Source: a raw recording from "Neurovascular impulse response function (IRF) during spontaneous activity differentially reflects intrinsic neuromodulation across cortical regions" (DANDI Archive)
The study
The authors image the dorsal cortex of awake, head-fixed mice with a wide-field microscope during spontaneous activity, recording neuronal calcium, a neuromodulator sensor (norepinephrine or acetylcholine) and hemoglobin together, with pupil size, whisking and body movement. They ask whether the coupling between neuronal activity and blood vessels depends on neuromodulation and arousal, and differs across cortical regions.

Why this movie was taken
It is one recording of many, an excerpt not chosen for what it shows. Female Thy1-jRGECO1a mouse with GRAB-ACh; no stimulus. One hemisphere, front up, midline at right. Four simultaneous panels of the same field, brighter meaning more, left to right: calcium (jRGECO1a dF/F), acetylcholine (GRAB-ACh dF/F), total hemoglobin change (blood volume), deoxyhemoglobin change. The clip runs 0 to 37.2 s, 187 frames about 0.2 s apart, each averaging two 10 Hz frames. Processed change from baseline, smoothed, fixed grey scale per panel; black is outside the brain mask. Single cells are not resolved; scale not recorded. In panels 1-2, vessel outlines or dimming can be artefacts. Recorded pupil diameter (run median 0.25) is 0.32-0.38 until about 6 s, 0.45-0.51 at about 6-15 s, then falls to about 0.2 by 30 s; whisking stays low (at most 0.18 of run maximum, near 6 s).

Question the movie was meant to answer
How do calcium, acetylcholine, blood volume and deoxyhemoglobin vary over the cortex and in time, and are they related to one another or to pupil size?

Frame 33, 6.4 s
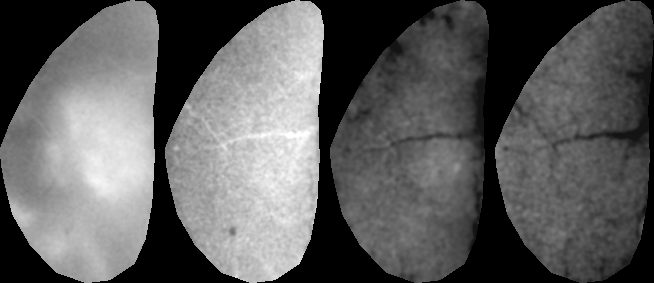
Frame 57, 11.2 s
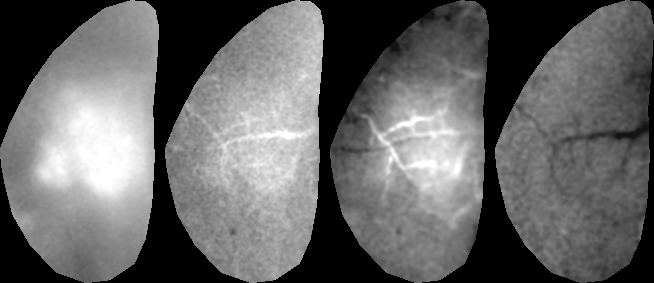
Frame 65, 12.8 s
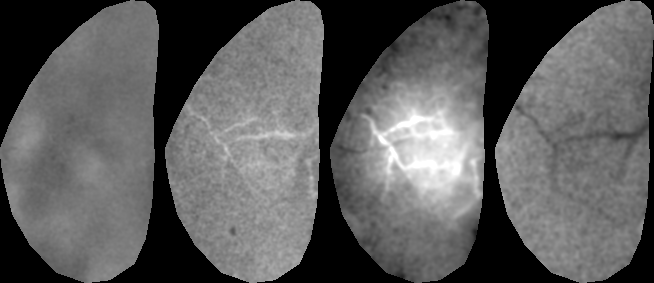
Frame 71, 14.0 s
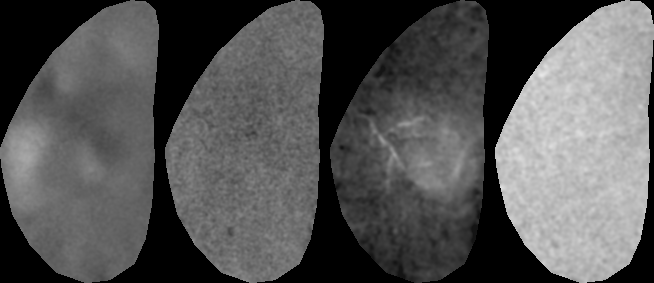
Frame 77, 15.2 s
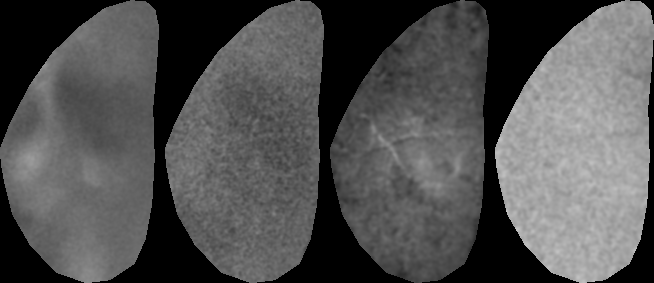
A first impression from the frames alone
Frontal blood volume seems to change its relation to calcium with arousal: low under the dilated pupil, high once the pupil shrinks. Seen: frontal and lateral blood volume sinks at 6.2-7.4 s. The frontal pole stays low to about 14 s while the central arterial tree fills, giving a centre-surround pattern. Frontal calcium in this period is mid-range and by eye not lower than at 20.2 s. At 19.0-21.2 s and 29.6-30.8 s, with a smaller pupil and lower GRAB-ACh, frontal tissue is among the fullest. Established: noradrenergic drive can constrict cortical vessels and sympathetic tone rises with arousal. Inference: arousal adds a constrictor or redistributing term that local dilation overcomes only where neurons are very active. Opposite regional signs could also explain why mean blood volume correlates only weakly with the pupil (0.38). Caveats: one arousal cycle, dark blotches at the anterior edge that suggest motion, and frontal bursts at 17-19 s that may account for part of the later filling.

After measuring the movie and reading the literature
Alert mouse: frontal blood volume stays low
When this resting mouse became more alert, blood filled the middle of its cortex but not the front, although the front seemed no less active than later, when the pupil was smaller and the front held more blood; a very similar pattern in frontal cortex is already published for running mice.

When neurons work harder, nearby vessels usually dilate. In this clip frontal cortex departs from that rule. As the pupil widens, the centre fills (HbT near 3.9 uM at 9-12 s) while the frontal region stays near 0.3 uM, although its mean calcium is the highest of any window, 3.7%. At 19-21 s the pupil is smaller, frontal calcium is 2.2% and frontal HbT 1.6 uM. Eroding the edge by 35 px does not abolish this, and image shifts in the aroused epoch stay under 1 px. The observation is confirmed in one arousal cycle.

What cannot be tested comes first: this mouse carries an acetylcholine sensor, and norepinephrine, breathing, blood pressure and drug block are absent. Any constrictor cause is inference.

Several results narrow the reading. Deoxyhemoglobin falls over the whole field, so frontal tissue is better oxygenated without more blood. The first dip is also a trough after a whole-field peak. Calcium follows deoxyhemoglobin on veins (-0.14 to -0.32% per uM over four movies); correcting by 0.22 leaves frontal calcium slightly higher in arousal, and by 0.5 makes it equal. The safe statement is that frontal calcium is not clearly lower. The matched-calcium comparison rests on 9 small-pupil frames, and with stricter bins this movie has none without heavier correction.

Across movies, the frontal pupil term given local calcium is negative in 4 of 4 movies with pupil data (3 mice): -1.07, -0.66, -0.84, -0.23, each below all seven of its swapped or reversed controls. Without the discovery clip the mean is -0.57. Central cortex averages 0.03; the lateral term is not secure. Against this, the term nearly vanishes in one movie under extreme correction or when central calcium is added, and is small in another. Opposite raw signs in front and centre occur in only 2 of 4, one weakly. Two movies without pupil show no negative frontal acetylcholine term.

The likely explanation is weak frontal dilation plus an arousal-linked constrictor influence that strong sensorimotor activity overrides. Passive redistribution, drowsy vasodilation and residual hemoglobin contamination remain possible. Clips were chosen for pupil variation, and zero is the authors' baseline, so constriction below rest is not measured.

Little is new. The dataset's abstract already reports that calcium-only prediction fails in high arousal and that adding norepinephrine, with vasoconstriction, repairs it; its paper was not found. Zhang and colleagues (PMC6893036) showed flat or slightly lower frontal volume in running mice despite more firing, with oxygenation rising. This clip extends that pattern to pupil-linked arousal with low whisking. Full runs with norepinephrine-sensor mice would decide.

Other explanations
1. Frontal calcium in arousal is inflated by HbR or light scattered from the bright centre. For: veins show contamination; at 0.9 % per uM the mean term halves to -0.37 and vanishes in 16123993. Against: that is about three times the largest vein slope measured (0.32); negative in 4 of 4 at 0.22 and 0.5. About 15% as full cause.
2. Passive redistribution (steal) to the active centre instead of frontal constriction. For: adding central calcium weakens the pupil term in 16123993 to -0.13 and central calcium itself is negative in 3 of 4. Against: the pupil term stays -0.75, -0.68, -0.23 in the others, and HbT in front and centre share positive fluctuations (+0.68 to +0.85 with central HbT in the model). About 10-15%; may coexist with the best explanation.
3. Small-pupil filling is drowsy or sleep vasodilation. For: large HbT rise in NREM sleep (PMC7758068). Against: changes of 1-2 uM vs about 32 uM in NREM there, not sustained. About 10%.
4. Frontal bursts at 17-19 s cause the later filling. For: they precede it. Against: fast plus slow calcium gives R2 0.04, 0.37 with pupil. The term survives removing the late filling. About 5-10%.
5. Motion or edge. Against: a check. Under 3%.

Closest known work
Nearest, opened: PMC6893036. Awake mice; in locomotion forelimb/hindlimb blood volume and flow rise while frontal cortex shows no change or a small decrease despite more spiking and gamma power, and oxygenation rises in both. Same: centre-surround sign, frontal decoupling, oxygenation up with flat volume. Differs: locomotion, electrodes, no neuromodulator sensor. Left as new: a similar pattern with pupil dilation at low whisking, with calcium and volume recorded together, in 1 clear movie. It cites Huo, Smith and Drew 2014 (not opened).
PMC4922613 (opened): pupil-correlated global hemodynamic component in visual cortex, noradrenergic origin suggested; no opposite regional sign.
PMC10592480 (opened): Thy1-jRGECO1a calcium, HbT and pupil; anterior lateral frontal fluctuations grow at low arousal; about correlation states.
PMC7758068 (opened): HbT rises in sleep; a rival.
PMC12516802 (opened): review; NE constriction may redistribute flow to active regions.
PMC11177117 (opened): imaging method.

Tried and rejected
Edge and motion artefact: rejected. A first script stopped on a library argument after spot tracking; redone. Acetylcholine as arousal term: not interpretable, lagged calcium and ACh correlate up to 0.98 centrally and 0.82-0.91 frontally in the four pupil movies; in 16123966 frontal ACh is +0.35, -0.09 detrended. Circular-shift nulls are weak for one smooth pupil trace, so swapped and reversed pupils were added. Outside the front the pupil term is less secure: posterior mean -0.41 (4% of nulls as low), lateral -0.42 (11%), so the lateral part of the finding is not established. ROIs were placed by eye, not by atlas.
Could processing or excerpting produce it? Averaging two 10 Hz frames and 1-1.5 px smoothing cannot produce a several-second regional difference. Excerpting can mislead: clips come from the half of the run where the pupil varies most, show one cycle or less, and zero is the authors' baseline, so absolute constriction below rest is not measured. The authors' hemoglobin correction of calcium can affect the calcium comparison (rival 1). Wide-field images mix depths and vessel types.

